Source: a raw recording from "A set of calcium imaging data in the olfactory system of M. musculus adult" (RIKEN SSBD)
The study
The authors use in vivo two-photon GCaMP imaging at several levels of the adult mouse olfactory system (sensory neuron cell bodies, their axon terminals in olfactory bulb glomeruli, and mitral/tufted cells), comparing activity during nasal airflow and during odors.

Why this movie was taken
It is one of a series of repeated trials at different airflow rates in the same field (posterior2); this is trial 2 at rate 50 (probably mL/min). It shows olfactory sensory neuron axon terminals in glomeruli; individual glomeruli are not labelled. The GCaMP variant is not recorded. Both panels show the same 509 x 509 µm field (1.99 µm per pixel). Left: fluorescence, fixed contrast. Right: dF/F against the mean of 0-9 s (black no change; red +12%, yellow +32%, white +60% or more; blue -10%, cyan -20%). 104 frames, 0.429 s apart, 0.0-44.2 s, as a 3-frame running mean. Stimulus times are not recorded; airflow onset at about 13 s is only inferred from sampled trials of the series, and its end is unknown. Motion and bleaching are not corrected. The scan is too slow to resolve sniffs; fast flicker or banding may be aliasing.

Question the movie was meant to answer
Does calcium in the sensory terminals change during nasal airflow at this rate, and if so where and when?

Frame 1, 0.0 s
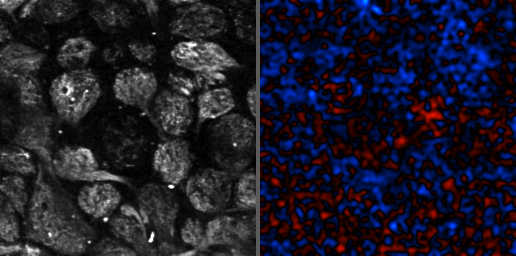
The sensory axon terminals are near rest, with no glomerulus clearly active. Each rounded patch of fine, mottled neuropil is a glomerulus, where axons of olfactory sensory neurons end on mitral, tufted and local interneuron dendrites. In the mouse, the axons entering one glomerulus normally come from neurons sharing one odorant receptor, so each patch acts as a separate input channel. Several narrow into fibrous tails, probably axon bundles entering from the nerve layer. The dark gaps between them probably hold unlabelled periglomerular cells and vessels.

When spikes reach a terminal, voltage-gated channels admit calcium, which drives glutamate release and brightens GCaMP; local interneurons can curb that entry by presynaptic inhibition. Airflow could excite the neurons because, in other work, many of them respond to mechanical pressure through the same cAMP cascade that odors use, and airflow drives about half of glomeruli by amounts that vary between them (PMC13116878). The trial asks which channels do so at this rate.

The dF/F map shows mostly weak, scattered rises and dips, as expected from noise and slight movement within the baseline period. The firmest is a rise of about 5% following part of the rounded glomerulus up and right of the very dim one near the centre. Resting brightness differs widely; this could reflect GCaMP level, axon density, depth or resting calcium, so it does not predict responsiveness.

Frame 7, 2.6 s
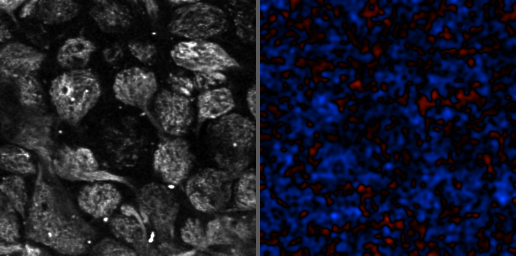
The terminals remain near rest, and no channel switches on. The map slips from mixed weak rises and dips to mostly weak dips, usually under 10%, which also cross the dark gaps between glomeruli. Changes shared with tissue holding few labelled axons suggest slight movement, focus drift or noise rather than presynaptic inhibition of particular inputs.

The weak rise in part of the rounded glomerulus up and right of the very dim one outlasts the 3-frame averaging, fades by about 1.5 s and leaves only a small remnant at 2.6 s. Its terminals may have been clearing calcium left by spontaneous spikes or breathing-driven input from just before recording, as pumps extrude it and GCaMP releases it. A small shift in focus could look the same, and the change is too weak to decide. Either way, it precedes the inferred airflow onset, so it is part of the baseline fluctuation that a flow response must exceed.

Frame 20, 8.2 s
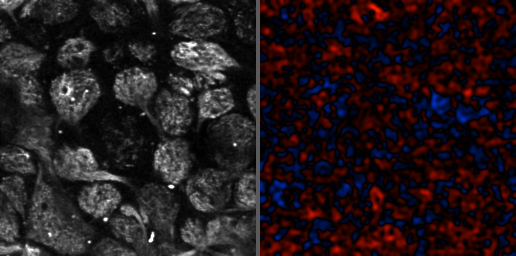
The terminals are still at rest, and no glomerulus shows a clear calcium transient. The field does drift slowly, with weak dips giving way from about 4 s to mostly weak rises. These rises cross the dark gaps and sometimes form horizontal bands, so they do not respect receptor-specific channels. Changing focus, or breathing and pulse movement sampled by the slow scan, is likelier than sensory firing. A broad, weak input arriving with each breath remains possible.

The rounded glomerulus up and right of the very dim one behaves differently: a patch inside it sits slightly below baseline from about 5 s while its surroundings rise. Its earlier weak rise is part of the 0-9 s reference, so this dip may simply be the later half of the same decline. That pattern strengthens the case for a local change, such as terminals clearing calcium, but does not require presynaptic inhibition, and local defocus could still mimic it.

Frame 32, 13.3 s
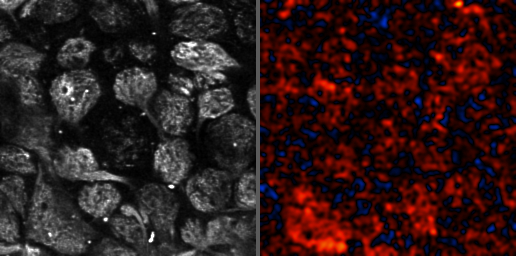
The first channel-specific calcium rise appears in the large, tapering glomerulus at lower left. Its terminals were indistinct from the surrounding drift at 12.4 s, but by 13.3 s a rise of roughly 5-13% fills much of its outline, strongest toward its lower edge. The speed and fit to one receptor-defined territory suggest that its sensory axons have begun firing and that calcium is entering their terminals. A lower-edge glomerulus beside it rises by about 7%, and the dim glomerulus at lower centre, right of the curled axon bundle, by a patchier 5%, so both may be starting with it.

The timing matches the inferred airflow onset. Mechanical excitation or trace odor in the air could both drive this, and the frames cannot separate them. Frame averaging blurs the start by about half a second, and the rise must persist to exclude a brief movement.

Elsewhere, weak rises have grown since about 9 s and still cross glomerular borders, so drift remains likely. The brightest glomerulus at upper right rose modestly by 12.4 s, too early and diffusely to assign to flow.

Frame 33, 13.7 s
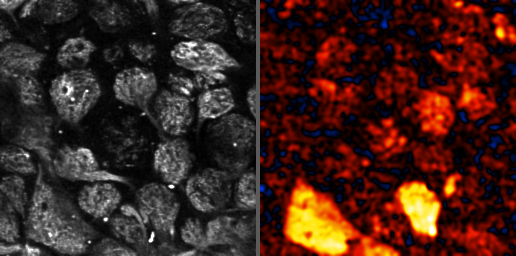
The sensory terminals of two glomeruli are now taking up calcium strongly, confirming a channel-specific response. In one frame the large tapering glomerulus climbs to roughly 25-45%. The dim lower-centre one overtakes it, nearing 60% at its narrow lower end, and brightens in raw fluorescence too. Both fill their outlines with sharp borders, while the round glomerulus between them stays near baseline, so movement or drift is now an unlikely cause. Many axons of one receptor type probably began firing together, opening terminal calcium channels. The narrow end may hold incoming axons, or simply have low resting fluorescence that inflates dF/F.

Weaker rises of roughly 10-25% appear in the rounded glomerulus up and right of the very dim one, its right-hand neighbour, and a glomerulus at the lower edge; part of the very dim one shows patchy rises. These channels may be less sensitive, sparsely recruited or slower. The selectivity fits either receptor-dependent flow sensitivity or trace odor.

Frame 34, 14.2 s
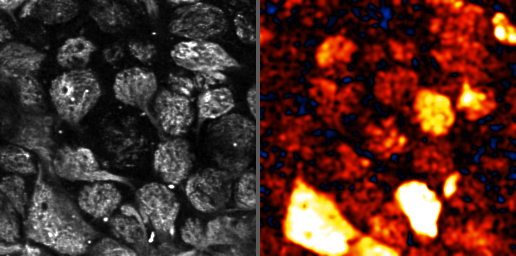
The response now spreads to more input channels, and those already active keep loading calcium. Terminals in the lower-centre glomerulus pass the map's 60% ceiling across most of its outline, and those of the large tapering one across about half. Raw fluorescence shows a larger relative rise in the lower-centre one, although the uncorrected dark level makes such a ranking approximate. The rounded glomerulus up and right of the very dim one climbs to roughly 25-35%, and the lower-edge one to about 30-50%. The rounded one's right-hand neighbour is hottest in one corner, suggesting uneven axon recruitment or a superimposed glomerulus. Part of a glomerulus at the upper right edge and a sliver beside the lower-centre one, both already rising at 13.7 s, also strengthen.

A small ring-like glomerulus at upper left now reaches 15-25%. Because gaps between glomeruli stay near baseline, this is local calcium entry, probably graded by receptor sensitivity. Weaker channels may have started simultaneously: the 3-frame averaging would stretch even an abrupt onset over this climb. The very dim glomerulus remains patchy, and the round one between the two strongest stays weak.

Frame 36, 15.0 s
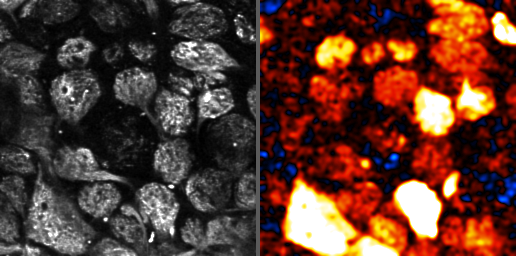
Sensory input is at or near its height across the field, and the sensory axons of more glomeruli are now loading calcium. Terminals in the rounded glomerulus up and right of the very dim one climb from roughly 30% to about 45-60% or more, while its right-hand neighbour's response spreads from the hot corner. The ring-like glomerulus reaches about 30-40%, and two small ones beside it rise to roughly 20-30%. Weaker rises fill the round glomerulus above the very dim one and sharpen in several upper-right and lower-edge channels. In raw fluorescence, the large tapering glomerulus has just stopped rising, while the lower-centre one still gains.

The rounded glomerulus keeps climbing longer than 3-frame averaging would stretch a single step. Continued firing, added axons, successive breaths or slow GCaMP binding could explain this; recruitment of less sensitive axons is one possibility.

The very dim glomerulus instead falls from a patchy 8% to about 4%. The same brief rise occurs there at the same moment in repeat trials of this field, so it is probably a weak, transient input at flow onset rather than random noise. Rapid adaptation of few responsive axons would fit, but a small tissue movement tied to the onset could also repeat.

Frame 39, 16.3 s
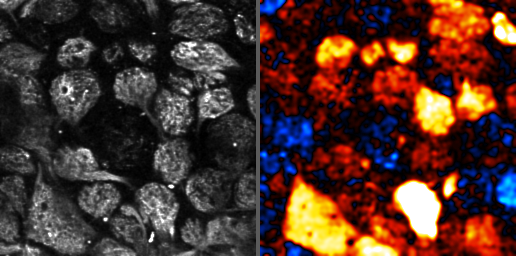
The strongest sensory input has passed its peak in several channels, whose terminals now lose calcium faster than it enters. The large tapering glomerulus falls from above 60% to roughly 30-50%, evenly across its territory, and the rounded glomerulus up and right of the very dim one and its right-hand neighbour also decline. The lower-centre glomerulus stays above the map's ceiling, but its raw fluorescence has already lost about a fifth of its peak gain, against about half in the tapering one. The two small upper glomeruli still climb, to about 20-25% and 40%. Receptor-neuron adaptation, waning airflow or presynaptic inhibition could slow calcium entry while pumps clear it; the unknown airflow end prevents a choice.

Two territories drop below baseline: a diffuse patch above the tapering glomerulus, by about 6% after a brief weak rise, and a right-edge glomerulus, by about 14%. Their fairly compact outlines permit reduced tonic firing or presynaptic inhibition, and repeat trials of this field show dips in the same two places. That repeatability makes random drift a poor explanation for them, although a movement or blood change tied to flow could also repeat.

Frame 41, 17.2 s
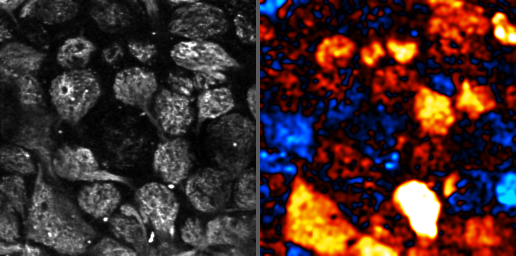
Calcium clearance now outpaces entry in most of the activated terminals, but sensory input has not collapsed all at once. The large tapering glomerulus eases to roughly 20-35%, its parts declining together, and the rounded glomerulus and its right-hand neighbour fall by a similar amount. The ring-like and other small upper glomeruli, which peaked later, now weaken too. The lower-centre terminals remain above the map's ceiling, yet raw fluorescence shows them down to about two thirds of their peak gain, while the tapering ones keep about a third. This gradual, unequal fall fits either reduced firing that persists or firing that has stopped while slow calcium removal and GCaMP unbinding prolong the signal.

The right-edge dip reaches about 17% and the patch above the tapering glomerulus about 10%. Their compact shapes, and their return in repeat trials, favour lower tonic firing or presynaptic inhibition over chance drift. The brightest upper-right glomerulus loses its weak rise, and shallow dips spread across the dim central glomerulus. Gaps as a whole stay near baseline, so any shared optical or blood-related decline is small here.

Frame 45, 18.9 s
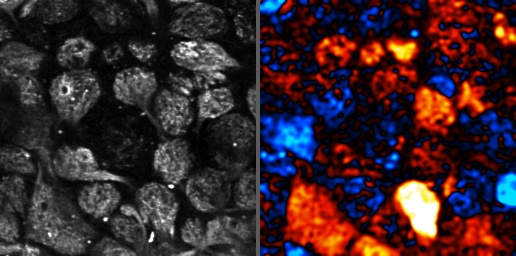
Calcium keeps draining from the activated terminals, but at different rates in different channels. The large tapering glomerulus falls to roughly 10-20%, and the rounded glomerulus to about 10-25%. The right-hand neighbour retreats to a forked core, which may mark its most strongly driven axons or a superimposed glomerulus. The lower-centre glomerulus now shows on the map the decline already under way in raw fluorescence, as its upper part and margins slip below the ceiling. By contrast, the rightmost small upper glomerulus falls little, to near 30%. One abrupt end to firing would need quite different calcium clearance between channels to give this spread, so continuing, unequally adapting input is plausible, though GCaMP saturation could delay the strongest channel.

The patch above the tapering glomerulus deepens to about 14%, while the right-edge dip holds at 18% or more. A small territory bordering the rounded glomerulus stays about 6% low. Persistence, sharp borders and recurrence across repeat trials argue against random noise. Other work finds GABA-B presynaptic inhibition of these axons largely confined within single glomeruli (PMC7335155), so lower tonic firing is likelier than inhibition spreading from active neighbours, but a focus change tied to flow remains possible.

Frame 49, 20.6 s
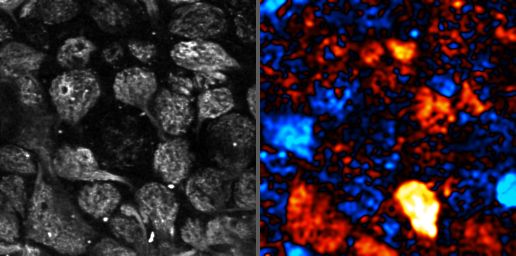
Calcium is still leaving the activated terminals, and weaker channels are approaching baseline while the strongest remains clearly elevated. The lower-centre glomerulus now falls below the map's ceiling across most of its outline, to roughly 35-60%, highest toward its narrow lower end. The rounded glomerulus drops to about 8-17% and turns patchy, the ring-like one nearly fades out, but the rightmost small upper one still holds about 20-30%. This unequal decay fits persistent, unequal input, although slower calcium clearance in some terminals remains possible.

The large tapering glomerulus falls to roughly 5-15%. Its left, middle and upper-right parts have lost nearly the same share of their peak, so it still behaves as one input channel.

The two main dips hold near 16-19% or more as the rises decay, so suppression, if real, is more sustained. Patchy, weaker dips in the round glomerulus and near the curled bundle could instead reflect slow optical drift.

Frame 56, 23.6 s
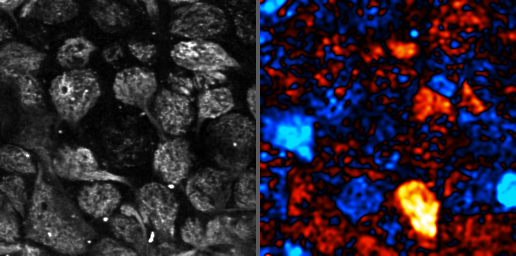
Calcium in the activated terminals keeps falling toward rest, while a new channel drops below baseline. The lower-centre glomerulus eases to roughly 25-50%, still highest at its narrow end, and the large tapering one fades to a patchy 2-9%. The rounded glomerulus changes little, near 14% in its upper part, and its right-hand neighbour keeps a small wedge. These remnants again fit unequal lingering input or slow calcium clearance.

The round glomerulus between the two strongest, which had itself risen by about 10% around 15 s, turns from patchy dips at 20.6 s to a dip of about 7% matching its outline by 21.5-21.9 s, and holds there. The same glomerulus dips similarly in repeat trials at this rate. This weakens my earlier drift reading and favours less tonic firing or presynaptic inhibition in its terminals. It emerges as its neighbours decline, so fast lateral inhibition scaling with their activity fits poorly; slower inhibition or adaptation of its own axons fits better. The two main dips persist near the map's 20% floor; raw fluorescence shows them deepening only slightly.

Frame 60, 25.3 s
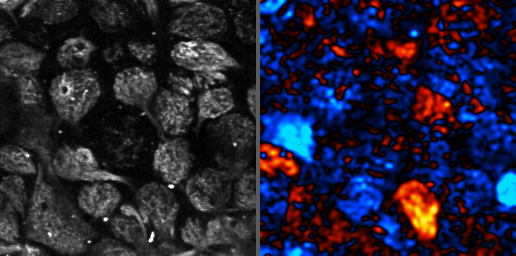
Sensory drive changes abruptly near 24 s: a previously quiet channel takes up calcium just as the strongest one starts losing it faster. The oval glomerulus at the left edge, just below the strongly dipped patch, shows a weak curved rise by 24.5 s that grows to roughly 10-20% across much of its outline by 25.3 s. At the same time the lower-centre terminals, after seconds of slow decline, drop from about 35% to 18%, their proportional loss rate rising roughly fourfold. The adjoining dip barely changes, so a simple shift of the shared border is unlikely.

Four repeats, three at this rate and one at a higher one, show both changes at nearly the same time, so spontaneous firing is a poor explanation. The likeliest common trigger is the end of airflow: drive to the lower-centre axons stops, while the oval's axons begin firing. The oval had itself sat about 5% below baseline from 17 to 20 s, and more deeply in some repeats, so its rise may be a rebound from reduced firing or release from presynaptic inhibition. A delayed odor trace remains possible, and the flow end is inferred, not recorded.

The rounded glomerulus weakens, its right-hand neighbour's wedge nearly disappears, and the main dips persist. Weak dips also spread across gaps, so slight optical drift may add to these declines.

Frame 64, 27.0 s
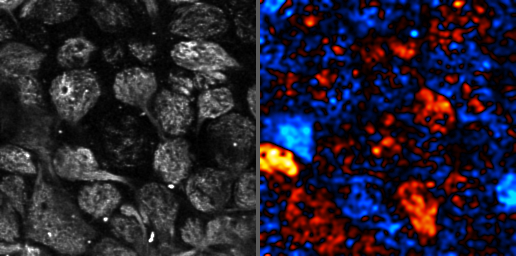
Sensory input to the late-responding oval glomerulus at the left edge keeps building, so its rise was not a brief flicker. Calcium in its terminals climbs steadily from about 10-20% to roughly 25-45%, with hotter spots, and fills its outline. This climb, over about 2.5 s since 24.5 s, is slower than the first burst in the strongest channels and fits growing recruitment or input summed over breaths.

The dips are easing at the same time: the adjoining patch and the right-edge glomerulus retreat from near 20% to about 15%, and the round glomerulus's dip breaks up. Tonic firing may be recovering or presynaptic inhibition lifting, as expected if the airflow has ended. The large tapering glomerulus and the rounded one regain weak, patchy rises, but so do the very dim glomerulus and nearby gaps, so upward optical drift probably contributes. The lower-centre terminals, however, still fall to roughly 3-19%, so their calcium clearance outweighs any such drift.

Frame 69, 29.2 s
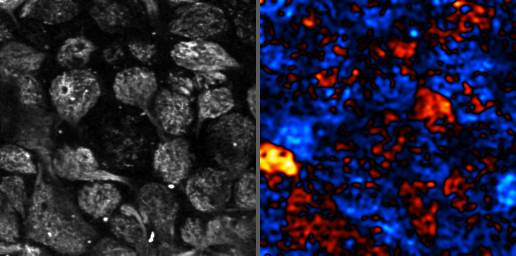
Sensory input to the late-responding oval glomerulus now looks sustained. Its terminals hold roughly 25-45% above baseline, peaking near 35% on average around 28 s, so calcium entry probably now balances clearance. The adjoining patch recovers meanwhile, from about 15% below baseline to about 11%. Fast lateral inhibition from the oval should have deepened that dip, so returning tonic firing or fading inhibition from another source fits better. The right-edge dip eases less.

The lower-centre terminals, the most strongly loaded earlier, drop from about 11% to a broken 3%, so their early response is nearly over. The rounded glomerulus instead holds about 4-12% across much of its outline, while the patchy rises in the very dim glomerulus shrink and nearby gaps turn slightly negative. This weakens my suggestion at 27.0 s that upward drift explained its regained rise; low, persistent or renewed firing of its axons is now likelier. The large tapering glomerulus stays too weak and patchy to decide.

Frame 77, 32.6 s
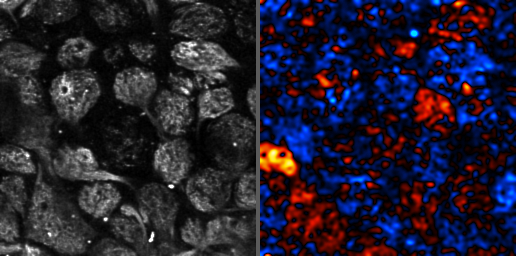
The suppressed channels keep returning toward rest while the late oval response slowly drains. The patch adjoining the oval recovers from about 11% to 6% below baseline, and the right-edge glomerulus from about 13% to 9%, consistent with returning tonic firing, lifting presynaptic inhibition or slow refocusing. The oval eases from about 32% to 24% on average, with its hottest spots shrinking, so clearance now slightly exceeds calcium entry.

The large tapering glomerulus keeps a faint excess of about 3-5%. It looks more continuous around 31 s, but the tissue around it brightens by as much, so this is not evidence of a new burst; a small steady input or incomplete clearance would fit. The rounded glomerulus still holds about 7%, clear of its slightly negative surroundings, suggesting persistent weak input. The lower-centre terminals flicker within a few percent of baseline, with no clear second response.

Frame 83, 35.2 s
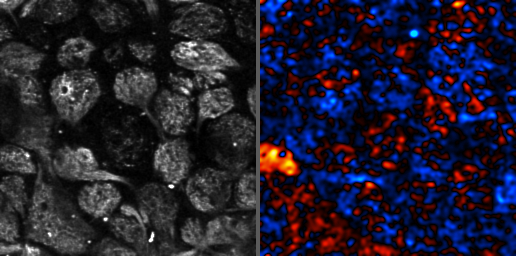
Sensory input is now winding down in most channels, with the late-responding oval glomerulus the main exception. The rounded glomerulus holds a weak rise until about 33.5 s, then breaks into patches and falls from about 7% to 3%, while the large tapering one stays at a patchy 3-5%. Their low-level firing has probably waned while pumps clear the remaining calcium. The lower-centre terminals are close to baseline, so their early response has essentially ended.

The patch adjoining the oval loses its coherent dip after about 33.9 s and returns nearly to baseline, while the right-edge glomerulus stays about 7% low. Rises and dips shrinking together argue against one uniform field-wide brightness drift and fit channels returning to their resting input, though local refocusing remains possible. The oval slips only slightly, to roughly 15-30%, so calcium entry probably continues there, or its clearance is slow. Patchy rises in the very dim glomerulus never fill its outline, consistent with noise over low resting fluorescence.

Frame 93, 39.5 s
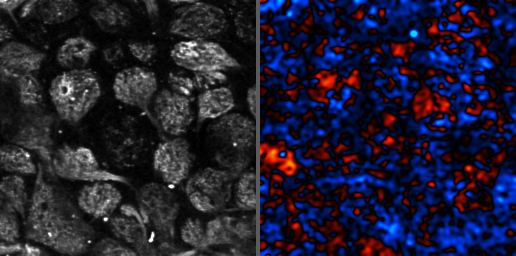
Sensory input is fading even in the late-responding oval glomerulus, as calcium clearance now exceeds entry there. Its terminals decline gradually from about 21% to 11% on average, keeping their outline, so firing has probably weakened rather than stopped abruptly, though slow clearance could also smooth an abrupt stop.

The large tapering glomerulus keeps its faint 4% excess until about 37.3 s and then sinks to baseline by 39.5 s, with no separate burst. The upper part of the rounded glomerulus holds near 5-6% throughout. Their different timing argues against one shared brightness change and permits a little lingering input to the rounded one's axons, but both signals are close to drift level.

The right-edge glomerulus stays about 7% low, so its recovery has stalled. The thin dip along the axon bundle leaving the glomerulus just right of the oval probably reflects slight displacement, because it follows a narrow, high-contrast edge.

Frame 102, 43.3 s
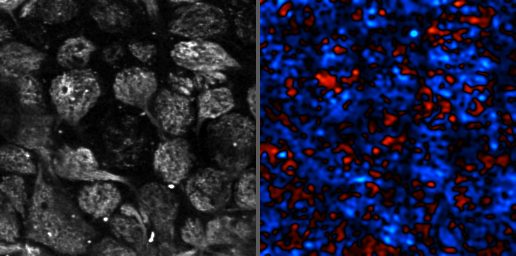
Calcium in the late-responding oval glomerulus has now nearly returned to rest, ending the last strong response. Its terminals decline steadily from about 11% to 2-3% on average, with only fragments higher, and the outline breaks up by 42.1 s, so pumps are probably clearing calcium with little new entry. Weak dips of about 2% spread over the field, so drift or bleaching may slightly exaggerate this fall.

The upper part of the rounded glomerulus slips from about 5% to 2%, and the large tapering one stays at baseline. A lower-edge glomerulus keeps a weak rise of about 3-5%, while the right-edge one stays about 7% low. In the large upper-left glomerulus, a steady rise beside a dip probably reflects slight displacement of its bright structures.

Thus this trial shows terminal calcium rising in selected channels near the inferred flow onset, with unequal decay, and a later, slower response in the oval, probably near the flow's end. It cannot separate mechanical drive from trace odor.

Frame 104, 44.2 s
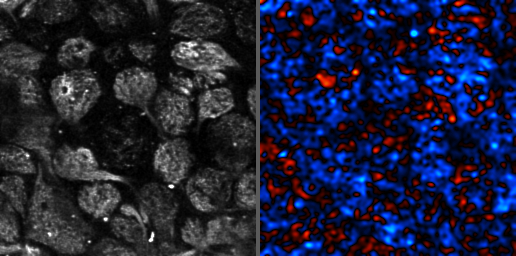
The sensory terminals end the recording close to rest, with no new strong calcium entry in any channel. The oval glomerulus at the left edge keeps only fragments of its late response, and the large tapering and lower-centre glomeruli show just scattered flecks, so their loads are essentially cleared.

The rounded glomerulus up and right of the very dim one averages about 1% above baseline, with a few flecks in its upper part and along its right margin. That is a change of about one point since 43.3 s, within the noise, so it gives no evidence of a fresh burst of firing. It does remain slightly above its surroundings, which lie a few percent below baseline, so a small lingering input there cannot be excluded.

The right-edge glomerulus remains about 7% low. Without a recorded airflow end or bleaching correction, this could be lasting suppression of its input or optical loss.

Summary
Each glomerulus gathers axons of olfactory sensory neurons that normally share one odorant receptor. Spikes admit calcium into their terminals, driving glutamate release and brightening GCaMP. The terminals stayed near rest until about 12.4 s, apart from weak drift. At 13.3-13.7 s, calcium rose in the large tapering and lower-centre glomeruli, which passed the map's 60% ceiling by 14.2-14.6 s. The rounded glomerulus, its right-hand neighbour, a lower-edge glomerulus and small upper and upper-right ones joined, most peaking near 15 s and two small upper ones near 16 s.

Responses then declined at unequal rates: by 17.2 s the tapering glomerulus kept about a third of its peak gain, the lower-centre one two thirds. Meanwhile a patch at the left and a right-edge glomerulus dropped to about 20% below baseline or more. Near 24 s the lower-centre decline sped up, and a quiet oval glomerulus began to rise, averaged about 35% near 28 s, and faded by 43 s; the dips eased from about 26 s. By 44.2 s most terminals were near rest. Unequal adaptation, lingering input and clearance probably shaped these courses.

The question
Largely yes. Terminal calcium clearly changes, and selectively: the 13.3, 13.7 and 14.2 s frames show rises filling some glomeruli while the round one between the two strongest stays weak. The 20.6 s frame shows unequal decay and local dips; 29.2 s shows the late oval response; 44.2 s shows near-complete recovery. Sharp glomerular borders make movement an unlikely cause of the strong rises. Three repeats at this rate show the same channels rising at the same moment, the same two main dips and the same late oval response, so these events are tied to the stimulus and not chance.

What remains open is what in the stimulus drives them. Valve times are not recorded; the shared changes at about 13 and 24 s suggest when flow began and ended. This trial has no zero-flow or odor-free control, so mechanical drive, trace odor and changed breathing cannot be separated. Rate dependence cannot be judged from one trial.

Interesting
1. The oval glomerulus rose about 11 s after the first responses. Its timing repeats in all four trials at this rate and coincides with faster calcium loss in the lower-centre glomerulus, so I am fairly confident it is a response to airflow offset. It had dipped about 5% beforehand, so rebound or release from inhibition is possible. Varying flow duration, with recorded valve times, would show whether it follows the offset.

2. The left patch and right-edge glomerulus dipped for many seconds, suggesting less tonic firing or presynaptic inhibition. My confidence is moderate: the dips recur in every trial at this rate, which random drift would not do, but defocus or blood absorption tied to flow could. Since GABA-B presynaptic inhibition is largely confined within glomeruli in other work (PMC7335155), reduced firing is the likelier cause. A calcium-insensitive reference fluorophore would test optical loss; blocking GABA-B and D2 receptors would test inhibition.

3. Calcium decayed at different rates between glomeruli while the parts of the tapering one declined together, so the differences lie between input channels. Adaptation or clearance may differ by receptor type. The unequal decay is clear; its cause is uncertain. Brief nerve-layer stimulation would compare clearance, and imaging the sensory neuron cell bodies would show whether their firing adapts unequally.

